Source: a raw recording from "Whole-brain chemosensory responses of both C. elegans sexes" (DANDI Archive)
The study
Adult C. elegans hermaphrodites and males (NeuroPAL strain with GCaMP6s in all neuronal nuclei) are held in the U-shaped trap of a microfluidic chip. Food, pheromone, odour, salt, osmotic and toxic cues flow past the nose in random order, each for 15 s followed by 45 s of buffer, to compare chemosensory responses across the brain between the sexes.

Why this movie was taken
It is one recording of many in that collection, not selected for what it shows. An adult male gets 450 mM NaCl from 15.0 to 30.1 s, its first presentation in the recording; buffer flows before and after. Left panel: whole field, head on the right (nose up), tail on the left, mid-body out of view. Green is GCaMP6s in neuronal nuclei (brighter means more calcium); magenta is a calcium-insensitive red marker of neuronal nuclei. Specks along the body can be gut autofluorescence. Right panel: same head enlarged 2x, GCaMP6s alone in gray. There are 160 frames over 0 to 59.77 s, about 0.38 s apart; left-panel pixels are 0.4 µm. Each frame is a maximum projection of 23 smoothed planes, so depth is lost. Contrast is fixed; motion and bleaching are uncorrected. Neurons are not labelled by name.

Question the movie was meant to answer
Does calcium change in head or tail neuronal nuclei around the salt pulse, and if so where, when and in which direction?

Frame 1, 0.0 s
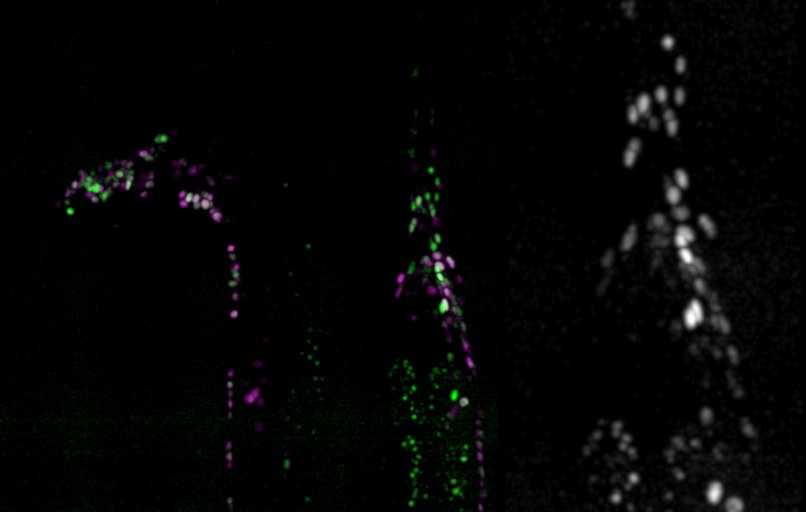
This male's nervous system is a set of ganglia linked by a nerve cord. Amphid sensory neurons have cell bodies behind the nerve ring and send dendrites to the nose. They signal to interneurons, which drive head and cord motor neurons. In other work, the ASE pair reports salt changes, ASEL mainly increases and ASER decreases, while ASH responds to aversive osmotic stimuli. Because 450 mM NaCl is both salty and strongly hyperosmotic, it could engage both pathways. The tail holds phasmid sensory neurons and the many male-specific mating neurons. Depolarisation admits calcium, which brightens nuclear GCaMP6s over about a second and dims it more slowly.

The nose is now in buffer, so this is the pre-stimulus baseline. Nuclei crowd the head ganglia, continue back as a single file along the ventral cord and cluster densely in the tail. GCaMP6s is already uneven: a tight group behind the probable nerve-ring region is brightest, and several tail nuclei are strong, whereas many cord nuclei show mostly the red marker. One frame cannot separate high calcium from high expression. The rows of specks behind the head, lacking red marker, are probably gut granules. Salt responses must therefore appear as changes from each nucleus's own baseline.

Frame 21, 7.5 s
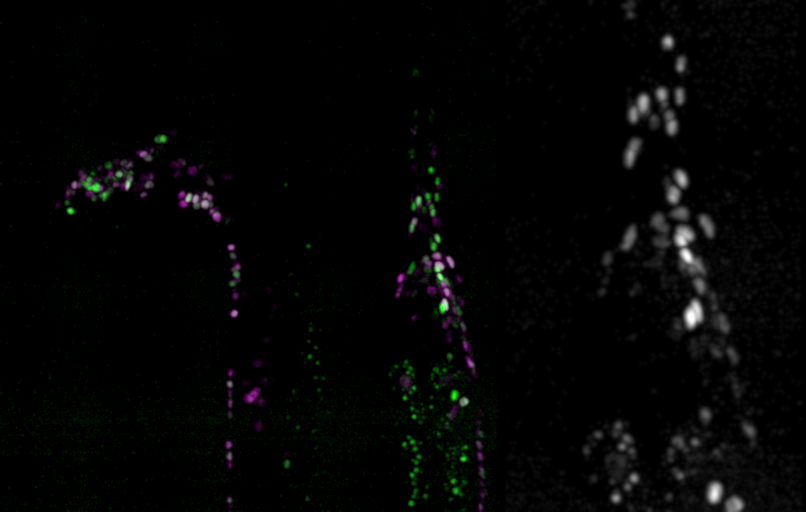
The male's nervous system holds a steady calcium baseline in buffer, with no rise or fall confined to GCaMP6s in head or tail nuclei over these 7.5 s. The anterior head nuclei and the strong tail nuclei keep their relative levels. A dim lateral nucleus near the probable nerve-ring region brightens and fades by about a quarter, but the calcium-insensitive marker changes with it, so small tissue movements explain this better than calcium. The brightest nuclei behind the nerve-ring region sit at the display ceiling, so a rise in them could not show.

In other whole-brain recordings, restrained worms often switch spontaneously between command states, with large transients in linked interneurons and motor neurons. No such switch is evident here. The head stays still, but the cord just ahead of the tail bows sideways by up to 1.4 µm between about 5 and 7.5 s, in two small peaks with both markers moving together. Local muscle contraction is a probable cause, and salt cannot be, since only buffer has flowed. From about 6.4 s a soft rounded patch also appears among the gut granules. It is strong in the red marker and weak in GCaMP6s, so it is probably not a calcium event.

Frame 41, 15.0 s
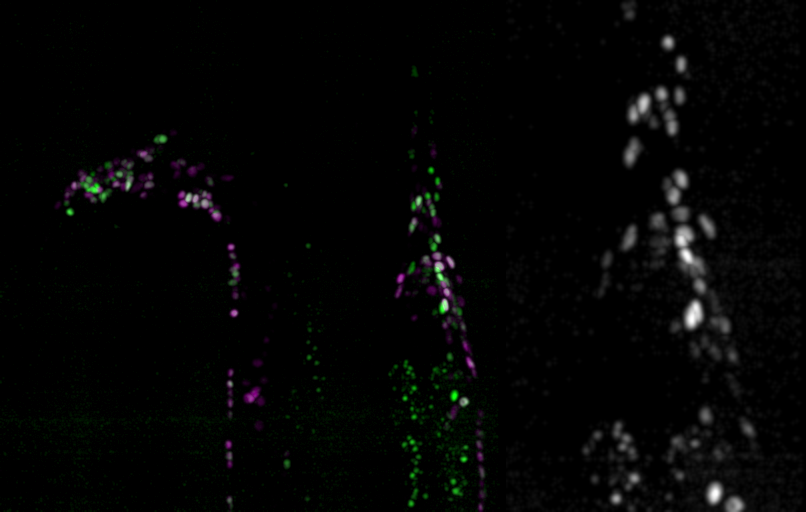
The male's nervous system reaches the salt switch still at its buffer baseline, with no sustained calcium rise or fall in head or tail nuclei. The anterior head nuclei and the strong tail nuclei hold their GCaMP6s levels, and the dim nuclei vary only within their earlier flicker. No coordinated switch in command state appears, so any synchronous change from here would stand out against about 15 s of quiet.

This frame coincides with the nominal start of the 450 mM NaCl pulse, so its lack of response says nothing about salt sensitivity. Salt must still reach the amphid endings, and nuclear calcium and GCaMP6s lag behind depolarisation.

The rounded patch among the gut granules gains a partner in the opposite granule row from about 8 s, and both fade in place by about 13 s while nearby neurons stay steady. Being far stronger in the red marker, they are probably gut tissue or contents entering and leaving the imaged depth. The cord ahead of the tail bows again near 12 s, by only about 0.7 µm, so this stretch moves repeatedly without salt.

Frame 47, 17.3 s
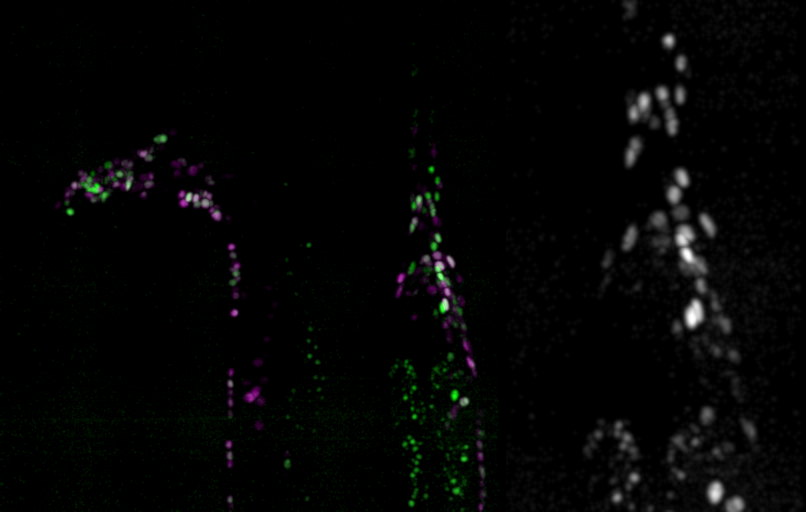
The male's nervous system shows no clear calcium response in the first 2.3 s after the nominal salt switch, although the switch is felt mechanically. Head, cord and tail shift together by about 0.1 µm within one volume of it, as a valve or pressure jolt would do. The head then starts to creep toward the nose, by 0.1 to 0.2 µm at 17.3 s. So flow in the chamber probably changed on time, though this does not show that salt reached the amphid endings.

The anterior head group and the strong tail nuclei stay near their GCaMP6s levels. A few nuclei step up or down by about a tenth at the jolt, and gut granules do the same, which points to a slight depth change. One dim lateral head nucleus brightens by about a quarter, but its red marker rises even more, so this is displacement or overlap rather than a salt response.

In other work, ASE and ASH usually respond within a few seconds of contact, so the next few seconds are the more telling window. A small rise in one sensory pair could be hidden by overlap, and the brightest nuclei are at the display ceiling. There is no immediate, brain-wide calcium change.

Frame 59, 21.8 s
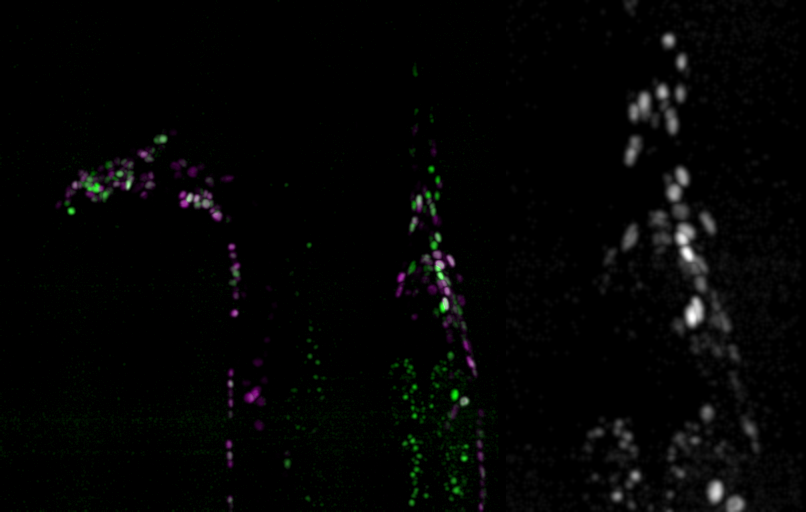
The male's nervous system still shows no clear calcium response nearly 7 s into the nominal salt pulse, while his head keeps sliding slowly toward the nose, now about 0.4 µm from its resting place. The posterior cord moves much less, so this is movement of the head and anterior gut rather than of the whole field. A pressure change at the nose, a slow postural change or loss of water to the hyperosmotic stream could each do this.

The anterior head group and the strong tail nuclei stay near their GCaMP6s levels, with changes of a few per cent to a tenth. The dim lateral head nucleus falls back toward baseline, again together with its red marker.

This quiet now carries more weight than at 17.3 s. In other work, ASH gives strong calcium rises to even 3 s of 300 or 500 mM NaCl, and ASEL to a wide range of increases [PMC8429449], so a strong response to promptly delivered salt should usually have begun. The frames argue against a large, widespread drive onto interneurons and motor neurons. They do not show that the sensory neurons are silent: slow delivery, a small rise in a dim nucleus, overlap or a nucleus at the display ceiling could each hide a response.

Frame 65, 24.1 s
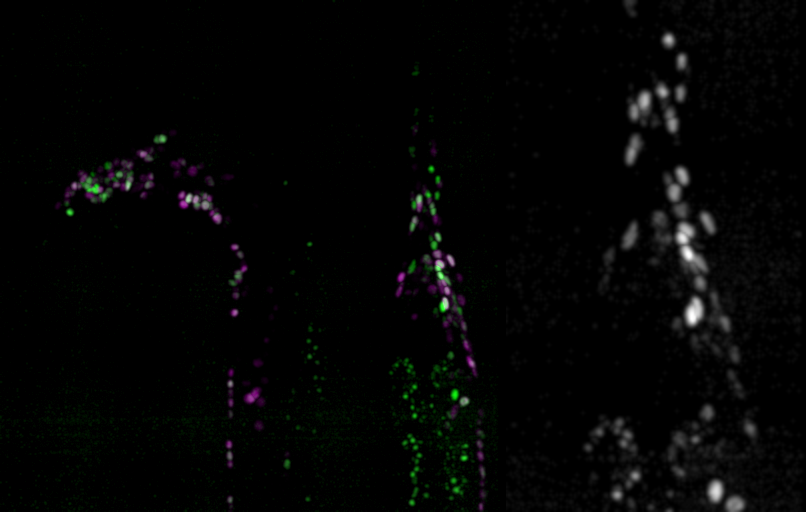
The male's nervous system still shows no clear calcium response 9 s into the nominal salt pulse. The anterior head group and the strong tail nuclei stay near their GCaMP6s levels. One anterior head nucleus looks slightly dimmer than at 21.8 s, but the change is too close to flicker and to the head's slow forward slide, now 0.5 to 0.6 µm, to call inhibition.

What changes quickly is posture. From about 22.9 s a short stretch of ventral cord just ahead of the tail bows sideways and reaches about 3 µm, a nucleus width, by 24.1 s, while the cord farther forward stays nearly put. Both markers move together, so this is tissue displacement rather than a calcium signal. The same stretch bowed less strongly near 5 to 7 s and near 12 s in buffer, so salt is not needed. Brief contraction of local body-wall muscle, or of the male's own diagonal sex muscles in this region, is a probable cause; shifting gut contents is another. No clear GCaMP6s rise in nearby cord nuclei accompanies it, so the frames do not identify a motor-neuron drive.

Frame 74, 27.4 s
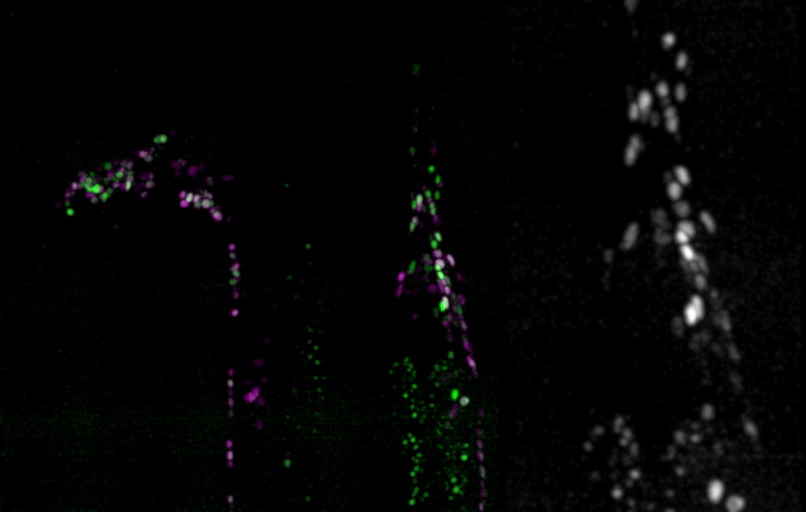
The male's head circuits still show no clear calcium response about 12 s into the nominal salt pulse, while the stretch of cord ahead of the tail recovers its posture. That bow peaks near 24.4 s at about 3 µm and is gone by about 25.6 s, with both markers again nearly in line. A short muscle contraction that relaxes would fit. In other work, the gut's defecation programme contracts posterior body muscle through released protons about every 50 s [PMC9374441]. Three bows near 5, 12 and 24 s are too close and irregular for that rhythm, so spontaneous muscle activity is the better reading.

The anterior head group stays near its GCaMP6s levels as the head slides on toward the nose, now about 0.7 µm. A dim lateral head nucleus dims by about a quarter in the last seconds, but its red marker falls more, so it has probably shifted rather than been inhibited. A tail cluster looks slightly brighter and more merged in this last frame, possibly because nuclei shifted together; only persistence would support a calcium rise.

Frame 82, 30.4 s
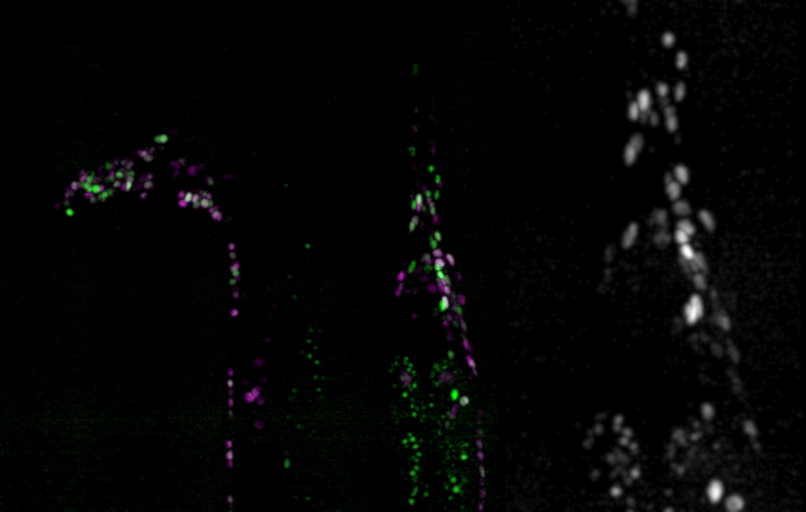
The male's head neurons finish the nominal salt pulse without a clear calcium response, while his head reaches its farthest point, about 0.9 µm nearer the nose than before salt. The slide began within about half a second of the switch and ran at a nearly steady pace through the pulse. The anterior head group stays near its GCaMP6s levels, and the dim lateral nuclei vary together with their red marker. The tail cluster's slight brightening at 27.4 s does not persist, so it gives no support for a calcium rise.

The anterior gut also changes. Soft rounded patches appear between the granules from about 27.8 s, one in each granule row, and remain to the end. They are much stronger in the red marker than in GCaMP6s, which argues against a calcium event, and they resemble the pair seen in buffer near 7 to 12 s. Gut cells or their contents moving into the imaged depth is one possible cause, and intestinal nuclei are plausible.

Salt nominally ended only 0.3 s ago, and a second small jolt of the whole animal marks that switch. ASER-type off-responses have not yet been tested.

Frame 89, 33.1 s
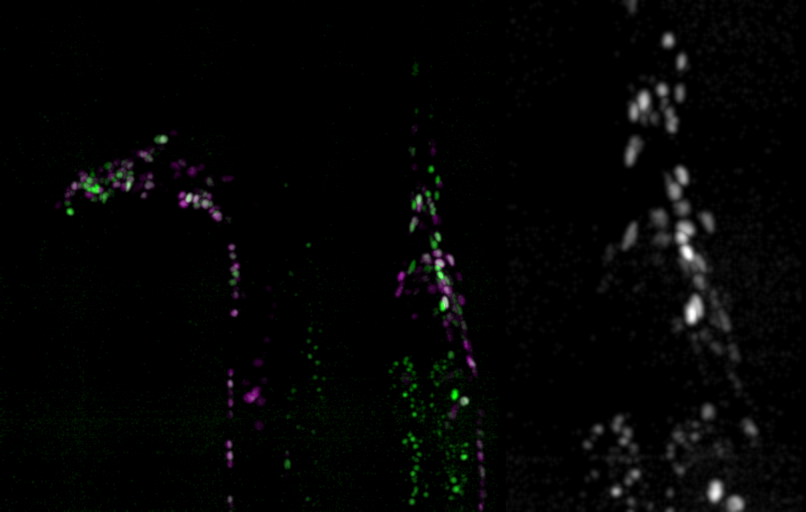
The male's head neurons show no clear calcium response in the first 3 s after the nominal return to buffer, but his head reverses its slow slide. It starts back from about 31 s, front of the head first, while the gut behind it has not yet followed. A movement that turns round within a second of each valve switch is tied to the change of stream, though pressure and salt cannot be told apart here.

Across the jolt at the switch, head nuclei read about 5% dimmer in GCaMP6s. The red marker dims by about half as much and gut granules brighten, so a small change in imaged depth is more likely than a calcium fall. The strong tail nuclei and the faint ventral-cord-side nuclei show no new trend. In other work, ASER is excited by a fall in salt, so an off-response could be starting now, but slow washout and the lag of nuclear calcium make this too early to rule one out.

The rounded patches in the anterior gut fade in place from both channels by about 33 s, while the surrounding granules remain. This second appearance and loss supports gut tissue or contents moving through the edge of the imaged depth.

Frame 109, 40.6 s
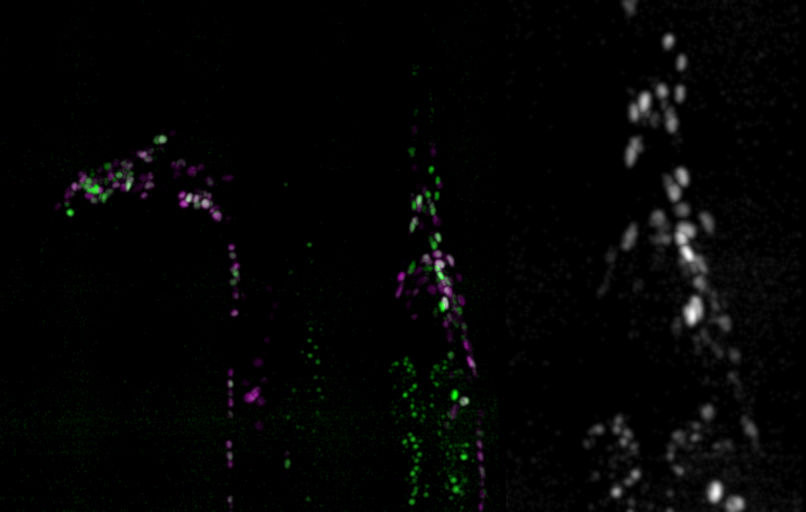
The male's nervous system stays at baseline through the first 10 s or so after the nominal return to buffer, so this fall in salt evokes no off-response that can be seen here. The anterior head group and the strong tail nuclei stay near their GCaMP6s levels. A dim lateral head nucleus brightens by about a third between 34 and 40 s, which could pass for an off-response, but its red marker rises more, so it has shifted or come clear of a neighbour. The front of the head has slid about a third of the way or more back from its farthest point, while the gut behind has hardly moved back.

This silence is weak evidence about ASER. In other work, ASER gave no calcium response to salt removal after 3 or 30 s of exposure and became responsive only after longer exposure [PMC8429449], although other studies do report responses to decreases. A 15 s pulse may thus evoke little. Its nucleus is also unidentified and could overlap a neighbour, and incomplete delivery of salt would explain the lack of both on- and off-responses. The cord holds its posture, giving no sign of a motor reaction.

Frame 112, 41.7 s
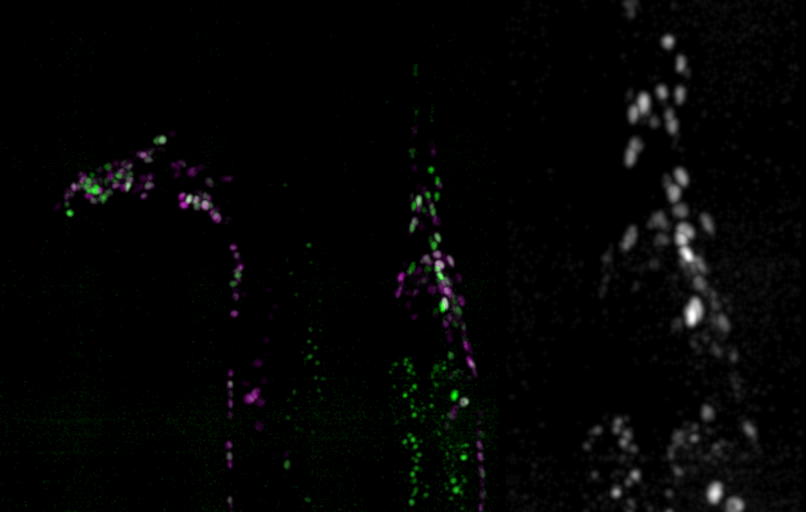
The male's cord just ahead of the tail starts to bow sideways again in the last fraction of a second, while his head neurons stay at baseline. The bow begins at about 41.3 s and reaches about 1.6 µm, half a nucleus width or so, by 41.7 s, with both markers moving together and the cord farther forward nearly still. This is again tissue displacement, with no clear GCaMP6s rise in those nuclei.

Just before it, at 41.0 s, head, gut, cord and tail all shift by 0.1 to 0.2 µm in the same direction within one volume. So uniform a step fits a jolt of the chip or stream better than a muscle contraction; whether it provoked the bow is a guess. The same stretch bowed near 5 to 7 and 12 s in buffer and near 24 s during salt. That irregular timing, in both conditions, argues against salt and against the roughly 50 s defecation rhythm known from other work [PMC9374441], and favours spontaneous local muscle contraction.

More than 11 s after nominal salt removal, the anterior head nuclei show no rise and the faint ventral-cord-side nuclei only flicker, so there is still no visible off-response.

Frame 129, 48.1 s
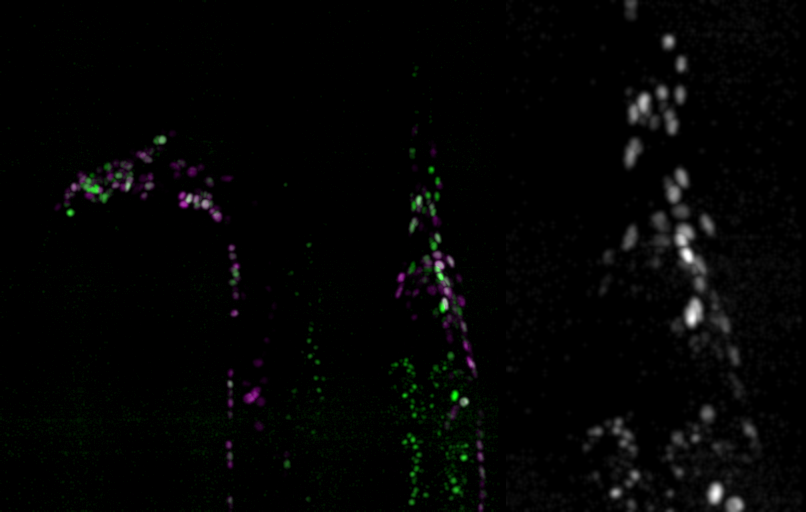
The male's posterior cord completes another brief bow, and his head neurons remain near baseline 18 s after nominal salt removal. The displacement peaks near 42.9 s at about 3.5 µm and has reversed by 44.0 s, with both markers moving together. This rise and relaxation over two to three seconds closely resembles the bow near 24 s. Larger than the two before salt, these bows still fit repeated local muscle contraction in both salt and buffer, probably spontaneous, though passive shifting cannot be excluded.

Among the faint nuclei where the head ganglia narrow into the ventral cord, one brightens from about 45 s, by up to a half, and stays brighter to the end. Its calcium-insensitive marker roughly doubles over the same seconds, so this nucleus has come into better view rather than gained calcium; a small roll of the tissue would do that. Its inner neighbour shows no lasting change. No wider switch in command state accompanies it.

The head continues its slow return, now about 0.3 µm from its place before salt.

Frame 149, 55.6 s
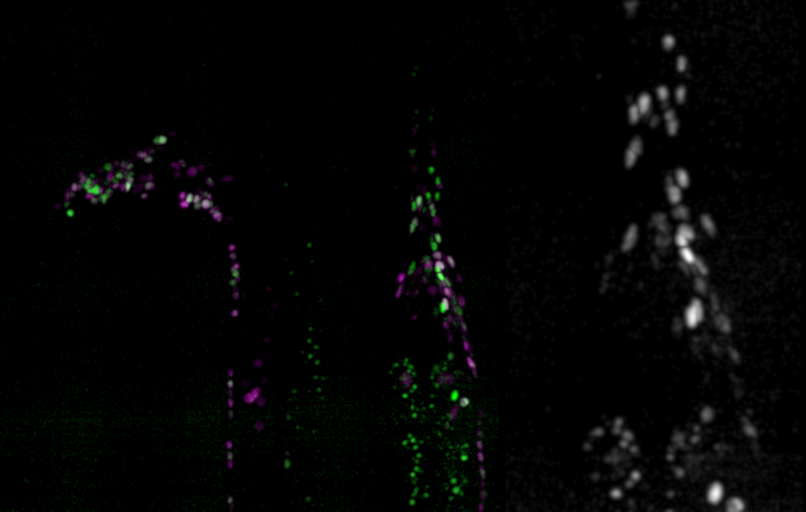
The male's head and tail neurons show no response 25 s after nominal salt removal, making a delayed, widespread response unlikely too. Head and tail nuclei now read roughly 10 to 15% dimmer in GCaMP6s than before salt. The calcium-insensitive marker has faded nearly as much, so slow bleaching and small depth shifts explain most of this rather than falling calcium. Where the head narrows into the ventral cord, the nucleus that brightened near 45 s stays visible for several seconds and then begins to dim, its red marker following the same course.

The posterior cord keeps its posture apart from a one-volume twitch of the field near 53 s, so the anterior gut is the part that changes. Soft rounded patches reappear from about 55.3 s, one in each granule row, much as near 28 s and again far stronger in the red marker. Their return to paired positions fits intestinal nuclei or other gut tissue moving into the imaged depth, perhaps through slow gut or pharyngeal movement. The recurrence long after washout gives no reason to tie it to salt.

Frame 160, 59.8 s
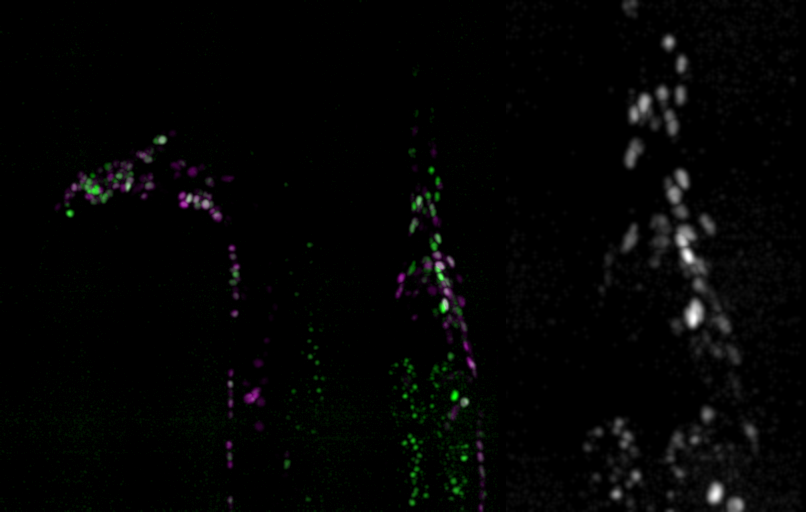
The male's nervous system ends the recording without a response, nearly 30 s after nominal salt removal. GCaMP6s is about 15% dimmer in the head and 20% in the tail than before salt, and the red marker is 11 to 14% dimmer, so most of this slow loss is bleaching or depth. The head has slid almost all the way back to its place before salt, and cord and tail stay in place.

The rounded patches in the anterior gut persist to about 58 s, then fade from both markers by the end. Similar patches came and went in buffer before salt and near the end of the pulse, so recurrent gut movement through the imaged depth, perhaps carrying intestinal nuclei, fits better than a salt response.

For this male's first salt pulse, then, no head or tail nucleus shows a calcium change that is clear and separate from the red marker, in either direction, at onset or removal. A sustained rise of about 30% in a well-separated nucleus should have shown. Smaller, briefer or overlapped responses, including in ASE or ASH, remain possible: neurons are unnamed, the brightest are at the display ceiling, and salt at the nose cannot be verified. Depth-resolved traces of identified neurons are needed.

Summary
In this male, amphid sensory neurons with endings at the nose feed head interneurons, which drive head and cord motor neurons; the tail holds phasmid and mating neurons. In other work ASE reports salt changes and ASH high salt and osmotic stress, so 450 mM NaCl could engage both. Here the nervous system stayed near baseline in buffer (0 to 15 s), through the nominal pulse (15.0 to 30.1 s) and for the following 30 s. GCaMP6s dimmed slowly, by about 15% in the head and 20% in the tail, and the red marker by 11 to 14%, so most of the loss is bleaching or depth. The larger swings in single faint nuclei that could be checked were shared with the marker. No coordinated change resembling a command-state switch appeared. The clearer events were mechanical. The head slid about 0.9 µm toward the nose during salt and slowly back afterwards. The cord ahead of the tail bowed near 5 to 7, 12, 24 and 43 s. Paired patches in the anterior gut came and went near 6 to 13, 28 to 33 and 55 to 59 s, mainly in the red marker.

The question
No head or tail nucleus shows a clear, lasting calcium change in either direction around the salt pulse that is separate from movement. The movie answers only partly. A sustained 30% rise in a well-separated nucleus should have been visible between 17 and 30 s, so a large, widespread on-response is unlikely. One very faint nucleus just behind the brightest pair reads about a fifth brighter from about 22 s, with little change in the marker; it is too dim and crowded to count. The movie does not show that ASE or ASH were silent: neurons are unnamed, nuclei overlap, the brightest sit at the display ceiling, and salt arrival at the nose is unverified. The lack of an off-response is weak evidence, since ASER may need longer exposure than 15 s before it responds to salt removal [PMC8429449]. Depth-resolved traces of identified neurons are needed.

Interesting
1. The head's slide starts within about half a second of the salt switch and reverses within a second of its end, and whole-animal jolts mark both switches. Another male given salt moved forward by about 0.8 µm in its pulse, a strong-odour male by about 0.3 µm, and a copper-treated hermaphrodite not at all. Stream pressure, posture or osmotic water loss could each contribute. Confidence is high for timing, low for cause. A buffer-to-buffer switch and an osmotically matched sugar pulse would test it.

2. The cord ahead of the tail bows four times, by 0.7 to 3.5 µm, twice before salt, without a clear GCaMP6s rise in its nuclei. Intervals of about 6, 12 and 19 s do not fit the roughly 50 s defecation rhythm [PMC9374441]. Spontaneous contraction of body-wall or male diagonal muscle is probable; confidence is low to moderate. Muscle GCaMP with tracked cord neurons would test it.

3. The paired gut patches appear three times, 21 and 27 s apart, in buffer and salt, and fade in place while nearby granules stay. Gut tissue, perhaps intestinal nuclei, moving through the imaged depth is possible; confidence is low for identity. Unprojected stacks and an intestinal nuclear marker would test this.

4. No coordinated transients appear for 60 s, though other restrained worms often switch command states. Quiescence, restraint or hidden small signals could explain it; confidence is low. Longer recordings and traces of AVA and AVB would test it.

